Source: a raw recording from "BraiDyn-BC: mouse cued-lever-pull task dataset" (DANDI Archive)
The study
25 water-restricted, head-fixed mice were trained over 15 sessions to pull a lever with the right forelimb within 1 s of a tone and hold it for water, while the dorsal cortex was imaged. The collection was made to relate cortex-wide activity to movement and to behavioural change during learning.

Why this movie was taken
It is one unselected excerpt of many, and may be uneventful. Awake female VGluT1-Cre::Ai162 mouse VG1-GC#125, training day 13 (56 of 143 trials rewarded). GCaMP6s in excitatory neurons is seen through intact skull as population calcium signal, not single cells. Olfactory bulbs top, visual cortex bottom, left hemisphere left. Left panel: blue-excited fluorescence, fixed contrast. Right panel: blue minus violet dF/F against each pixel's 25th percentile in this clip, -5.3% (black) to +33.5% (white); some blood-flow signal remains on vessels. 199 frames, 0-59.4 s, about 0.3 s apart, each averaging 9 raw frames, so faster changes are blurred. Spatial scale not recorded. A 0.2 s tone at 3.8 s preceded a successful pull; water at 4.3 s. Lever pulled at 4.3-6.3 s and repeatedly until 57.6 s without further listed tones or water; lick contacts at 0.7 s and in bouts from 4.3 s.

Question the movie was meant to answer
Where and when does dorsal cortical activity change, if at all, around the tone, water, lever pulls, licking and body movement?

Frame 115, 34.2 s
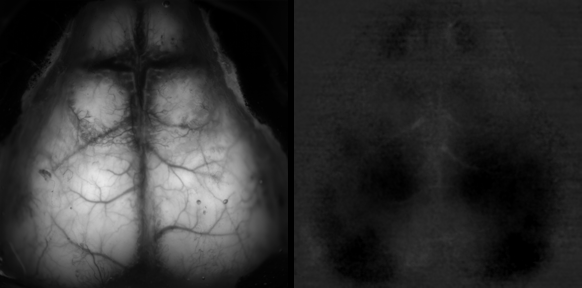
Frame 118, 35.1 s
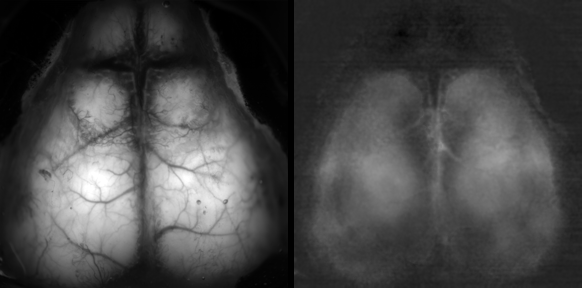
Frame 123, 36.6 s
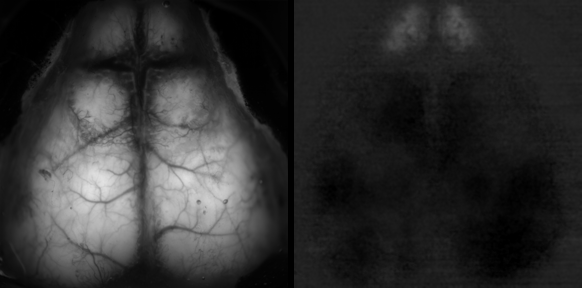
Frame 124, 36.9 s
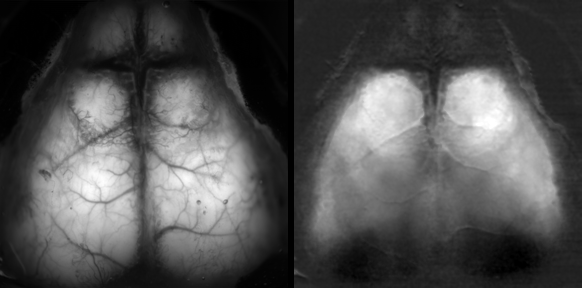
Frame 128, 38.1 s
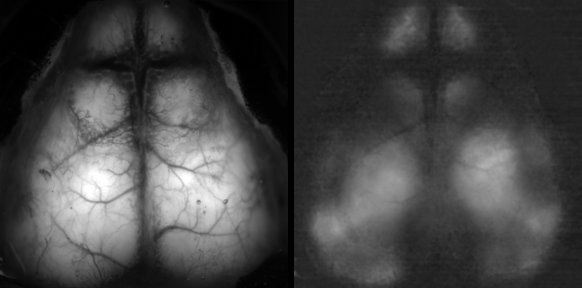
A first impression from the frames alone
Largest frontal event of the clip starts before the lever moves and leaves visual cortex below reference. Seen: frontal cortex goes from below reference at 36.6 s to near the display limit at 36.9 s and saturates at 37.2 s. Paired visual areas stay dark behind a fairly sharp border. The pull is recorded only at 37.3 s, and the 2 s body-sensor average is not high. Inference: a strong command before a brief pull, or a synchronous frontal discharge that triggered or accidentally preceded it. Its layout is nearly the complement of the 15.6 s burst, so the clip may hold two kinds of abrupt event. Bright vessel edges and a shift of about 0.2 pixel mean motion may inflate it.

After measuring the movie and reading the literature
Spike-like frontal flashes in one GCaMP mouse
In all three one-minute clips of one mouse, the front and sides of both hemispheres light up in sudden, very large flashes that mostly have no lever pull after them and resemble the abnormal epilepsy-like events known from some calcium-sensor mice, although no electrical recording exists to prove it and the dataset's paper says its animals show no such activity.

The deciding test, simultaneous LFP, cannot be run here; nor can full-rate imaging or face video. What follows separates what is seen from what is inferred.

Seen. At 36.9 s, population calcium signal in frontal and anterolateral cortex of both hemispheres jumps from -2.4% to +27.9% in one 0.3 s frame, reaches about 33% (display-limited; about 37% in blue alone), and lasts about 0.7 s at half height. Visual cortex was already dark and stays so; the border is a gradual fall-off. Image shift is 0.05 px. The event is present in the blue channel alone and the background is flat, so processing or averaging did not create it. The 0.3 s averaging does hide its true speed and its lead over the pull listed at 37.3 s.

It is far outside the clip's behaviour-related activity: 13 other pulls peak at 10.8 +/- 1.4%, and its movement bin lies 26 points above the movement line.

Counts. One-frame frontal rises above 15% number 2, 6 and 12 in three clips of this mouse, and none in three clips of two other mice; an ROI-free test gives 2, 5, 7 against 0. In the other two clips, 16 of 18 events share the map of frame 124, against 12 of 77 small rises in this mouse. None of those 18 has a pull in the next 0.65 s, and they follow neither tone nor load-sensor movement beyond chance.

Against. Both fast events of the main clip do precede pulls. Amplitude is partly graded, and the other mouse at rest has 13 rises above 8%. A prominence-width cut alone does not separate mice. The 15.6 s burst has a different map. The main-clip rate is below the published range. The comparison mice are younger and only two, and the 15% cut was chosen after looking.

Inferred. Interictal-like discharge is the best reading, about 70%; an unrecorded startle or facial movement is the main rival. A motor command is not needed for these events in general. Whether this one drove the 37.3 s pull is untested.

The kind is known: Steinmetz et al. (PMC5604087) describe it with LFP, but their incidence table has no Ai162 row. What remains is one probable case in a VGluT1-Cre::Ai162 mouse. The source paper states its animals showed no such activity (Fig. S2, not viewable); this mouse appears to be an exception. I claim nothing about the other mice beyond the three clips counted. The paper it cites for Ai162 (Daigle 2018) could not be opened, so the case may already be documented for the line.

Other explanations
1. Arousal, startle, or whisker/face movement not captured by lever or load sensor: about 17%. FOR: load sensor is coarse (2 s means), amplitudes are partly graded, the other resting mouse has rises up to 13%. AGAINST: no rise >15% in 3 clips of other mice; no link to tone or load movement. Face video would test it.
2. Motor command for a brief pull: about 10%. FOR: 2 of 2 main-clip events are followed by a pull (shift test p 0.044, n = 2). AGAINST: 0 of 18 in the same mouse's other clips; other brief pulls reach about 10%. The pulls could also be effects of a discharge; untested.
3. Motion, illumination, haemodynamics or display: about 3%. AGAINST: 0.05 px shift, visual cortex unchanged in the same frame, same in blue alone. A vascular residue is visible on midline vessels.
4. Two kinds of event (15.6 s v 36.9 s): cannot be excluded. FOR: map correlation -0.20. AGAINST: other events in this mouse span visual/frontal ratios -0.35 to 0.76.

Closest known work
PMC5604087 (Steinmetz 2017, opened). Same: large, brief, nearly always bilateral flashes in frontal, motor and somatosensory cortex, usually weak or absent in visual cortex, distinct in prominence-width, no obvious behavioural sign, 63 of 175 mice. Differs: mostly Emx1-Cre/Ai93, supported by LFP; its incidence table has no Ai162 row; Slc17a7 with Ai95 0/7, Slc17a7;Camk2a-tTA;Ai93 1/5. What is left as new: a probable case in a VGluT1-Cre::Ai162 mouse, in a dataset described as free of it.
PMC6086366 (Daigle 2018, source's reference 28 for Ai162 and for such activity): could not be opened; it may already report this line.
PMC9671502 (opened in part): activity seconds before self-initiated pulls; averages, not abrupt events.
PMC5550430 (abstract only): drug-induced focal visual-cortex interictal events.

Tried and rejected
Rejected as causes: registration, splicing, lamp change, display scaling; load-sensor movement and pull duration; tone locking.
Not supported: pull triggering, 2/2 in main but 0/18 elsewhere. Fewer events in the clip with more pulling (2 v 6 and 12) is one clip per session, so not claimed.
Measurements discarded: onset lead from a base+5% crossing overlapped earlier pulls; a prominence >20 and width <1 s cut did not separate mice (mouse #53: 126 block peaks, resting clip 138, main 153). Visually the tall narrow cluster is clear in mouse #125, but mouse #53 has a smaller one (prominence to about 30).
Limits: frontal boxes were not atlas-registered in other mice, but the ROI-free wide-area test gives 2, 5, 7 versus 0, 0, 0 rises >15%. One clip per session. The 15% threshold was chosen after seeing the data.

